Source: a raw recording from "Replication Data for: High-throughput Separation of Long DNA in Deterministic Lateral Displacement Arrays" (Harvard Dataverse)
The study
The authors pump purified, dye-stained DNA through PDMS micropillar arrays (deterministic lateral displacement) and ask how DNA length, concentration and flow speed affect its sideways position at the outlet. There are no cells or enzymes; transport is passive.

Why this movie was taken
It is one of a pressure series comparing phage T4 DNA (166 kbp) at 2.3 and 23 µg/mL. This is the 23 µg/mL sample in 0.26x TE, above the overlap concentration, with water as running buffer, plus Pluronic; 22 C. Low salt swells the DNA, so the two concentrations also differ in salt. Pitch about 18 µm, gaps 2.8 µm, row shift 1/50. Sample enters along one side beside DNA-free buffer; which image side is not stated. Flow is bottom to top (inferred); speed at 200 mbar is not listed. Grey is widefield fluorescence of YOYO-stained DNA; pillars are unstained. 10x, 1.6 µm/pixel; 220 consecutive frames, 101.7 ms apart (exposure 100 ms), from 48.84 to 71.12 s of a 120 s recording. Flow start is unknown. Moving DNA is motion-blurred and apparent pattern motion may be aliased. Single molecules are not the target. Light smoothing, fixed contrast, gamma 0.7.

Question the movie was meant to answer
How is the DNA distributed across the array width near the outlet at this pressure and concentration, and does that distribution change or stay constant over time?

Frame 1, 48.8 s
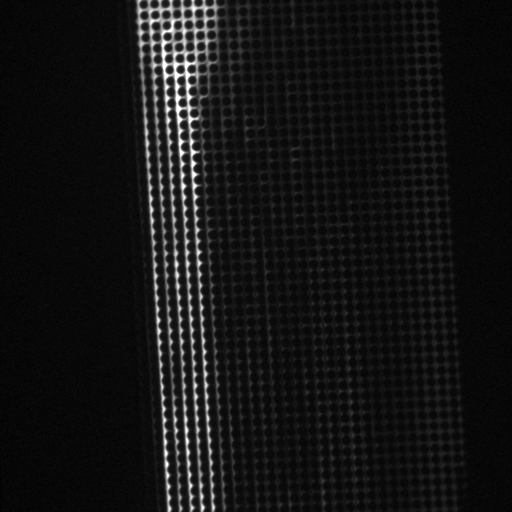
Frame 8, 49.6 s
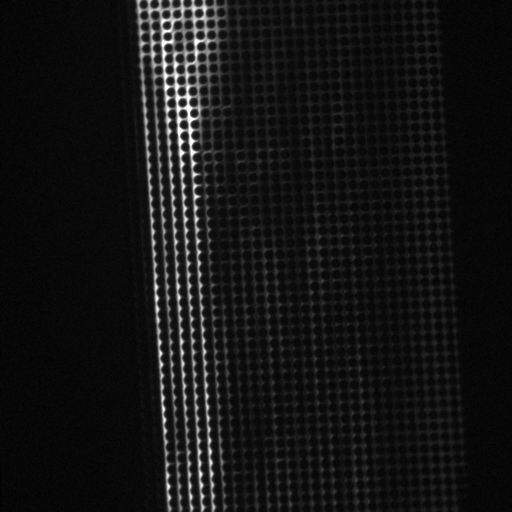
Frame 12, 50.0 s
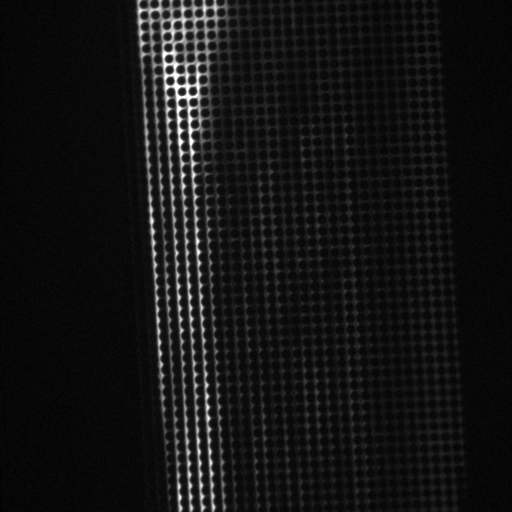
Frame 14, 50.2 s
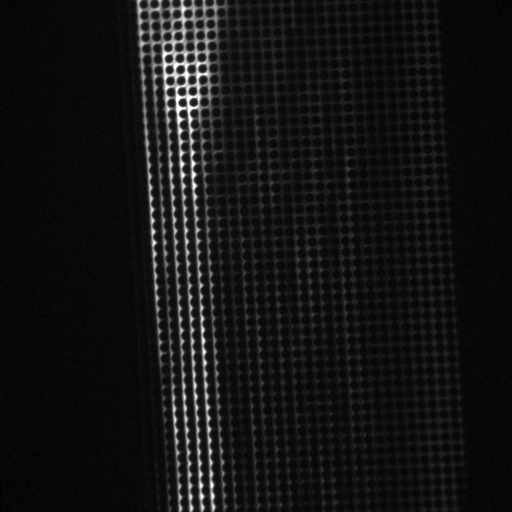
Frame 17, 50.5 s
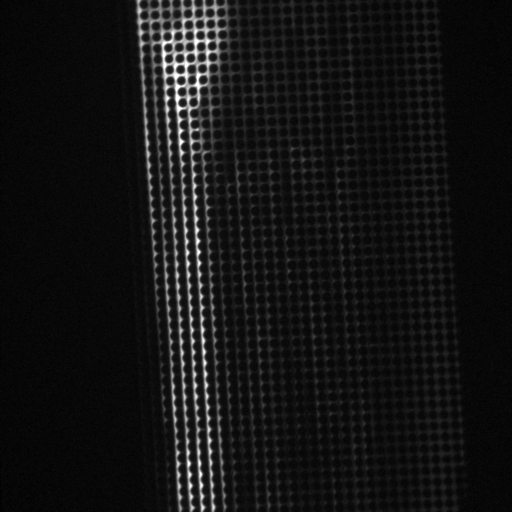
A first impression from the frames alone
DNA slows several-fold in an array of apparently constant width, so the missing flow must go elsewhere or the DNA must lag the fluid. Seen: patterns in the dense lanes go from about three rows per frame to about one. Patterns in the dilute lanes go from about five to one or two. The pillar lattice itself does not visibly widen. Established: flow of an incompressible liquid through a constant cross-section cannot slow everywhere at once. Inference: the channel may become deeper or bulge there, fluid may leave sideways or above the pillars, flow may speed up in lanes with too little DNA to show it, or DNA may lag the fluid by hooking on pillars. A local elastic instability alone does not easily explain slowing in both dense and dilute lanes. The emptying front of the edge lane crosses the whole view in about 1.4 s, which supports the fast upstream speed without relying on frame-to-frame matching. The slow speeds could still be aliased.

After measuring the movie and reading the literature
DNA threads slow where they fill the pores
In two recordings, concentrated DNA near the end of a pillar array slowed two- to four-fold just where it stopped running as thin threads and filled the pockets between pillars, while roughly the same amount of DNA still passed in the dense stream.

What would settle the cause, water speed from beads and channel depth, cannot be tested here. Two checks also came out partly against my reading: pore filling explains only about half of the slowing, and speed follows filling only weakly over time.

The slowing itself is real. At 200 mbar, 17 of 18 measurable lanes fall to 0.7 of their upstream speed or less in the last 15-18 rows, 12 of them to half or less; at 100 mbar, 15 of 17 and 11 of 17. Dense lanes go from three pillar rows per frame to about one, dilute lanes from five to about two. Streaks bend continuously and independent delays agree, so it is not aliasing. The lattice does not widen. At 1000 mbar the same bright patch appears and follows the stream, but speed there could not be compared.

The first reader concluded that flow is missing. Part of that is a tracer effect. Upstream, DNA runs as threads in line with the gaps and the pockets between successive pillars are nearly dark (9% of gap brightness). Where speed falls, the pockets reach 78%, in single frames too. Dense-band DNA rises threefold while brightness times speed stays within about 25% of upstream, or 0.72-0.94 without vignetting correction. So most dense-stream DNA still passes, spread over a larger and slower part of the pore. Geometry allows up to 2.8-fold slowing this way; this is arithmetic.

DNA also spreads between lanes. Across the front, 10 of 20 lanes at 200 mbar and 10 of 22 at 100 mbar receive their signal from a lane to the left; none from the right; upstream none hop in 84 tests. The rest are mostly too weak to call. The shift is much faster than the 1/50 row shift. Left-edge lanes keep their speed at rows where dense lanes have slowed, which speaks against a uniformly deeper channel.

What remains, gap transit at roughly 0.4-0.75 of upstream and dense lanes at 100 mbar slower than geometry allows, leaves room for bypass through DNA-poor lanes, DNA lag, or flow turning to an off-axis outlet.

The source mentions concentration variation along the stream and a 'wave peak close to the array outlet' at far higher speed, and calls the 100 mbar stream stable. The nearest paper opened, PMC10603618, describes DNA-depleted dead zones that fill when a viscoelastic wave passes. I read this as a near-standing case of that behaviour in one sample at two pressures. What holds it near the array end, and whether it needs high concentration, is untested.

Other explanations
1. Temporal aliasing: ~2%. Continuous streaks, agreeing delays, repeat at half the pressure.
2. Deeper or bulging channel, or flow over pillars: ~8% as main cause. It would raise intensity and lower speed together. Against: left-edge lanes keep their speed at rows where dense lanes are already at 0.5-0.8, the patch moves with the stream, dense-band pillar centres stay dark at 2-3% of gap. Against that, dilute-band pillar/gap rises 0.05 to 0.10, possibly haze. Depth unmeasured.
3. DNA hooked on pillars lagging the water: ~15% as main cause, plausible contributor; would explain dense lanes slowing beyond the geometric limit. Beads needed.
4. Bypass around a viscous slow region: ~30% as a major contributor, compatible with the best explanation. For: rightward hops (10 of 20 and 10 of 22 lanes, none left). The apparent speed-up at far right at 100 mbar rests on ~1-frame delays and is weak.
5. Fluid leaking out with its DNA: ~3%; dense flux is roughly kept, though dilute-lane flux falls.
6. Flow turning to off-axis outlets at the array end: ~12%. All resolved hops go right at both pressures, which fits; at 1000 mbar the stream brightens without an equal rightward shift. Outlet layout not available.

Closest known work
NEAREST OPENED: PMC10603618 (passages). Triangular pillars, DNA. Same: stable DNA-depleted dead zones that fill abruptly as a viscoelastic wave passes; flow resistance changes at wave onset. Differs: pillar shape, travelling waves, no DNA slowing or flux balance in the passages read.
PMC10893274 (opened; passages): same group; quadratic, hexagonal and disordered arrays. Same: low-DNA regions between pillars, accumulation and shedding, cites 'dead zone washing'. Differs: travelling waves, no row shift, no standing slow zone near an outlet.
Strom et al. 2023 Lab Chip, 'Short and long-range cyclic patterns...': cited by both; not found openly, not read; may already contain this for circular pillars.
PMC13176011 (opened; passages): simulated recirculation in pores, background only.
PMC6274506 (not opened): PDMS bulging around obstacles, bears on rival 2.
LEFT AS NEW: speed measured across such a front, lane hops, and its near-fixed place by the array end at 100-200 mbar.

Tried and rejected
First speed estimates hit the 80 px/frame ceiling because lamp flicker (7% SD) correlates all rows; dividing by static right-hand lanes fixed it. Upstream speed at 1000 mbar could not be measured. Same-lane speeds beyond the front in dilute lanes are unreliable because signals change lane, so some lane minima in a check may be biased. Vignetting correction used right-hand lanes that may themselves change with y; results with and without are both given.
AVERAGING AND EXCERPTING: filling is in single frames, so time averaging did not make it. The 100 ms exposure blurs motion along lanes by up to ~5 rows but cannot light pockets in one region only. About 0.75% of dense-top pixels are clipped against 0.01% below, which can inflate pocket/gap slightly but not from 0.09 to 0.78. Gamma was inverted before measuring. The 22 s excerpt cannot show how the front forms or whether it lasts.
A fixed front was rejected at 200 mbar (fill at y=80 falls 0.57 to 0.23); at 100 mbar it is steady. My earlier statement that the far-left lanes hardly slow was too broad and is narrowed.

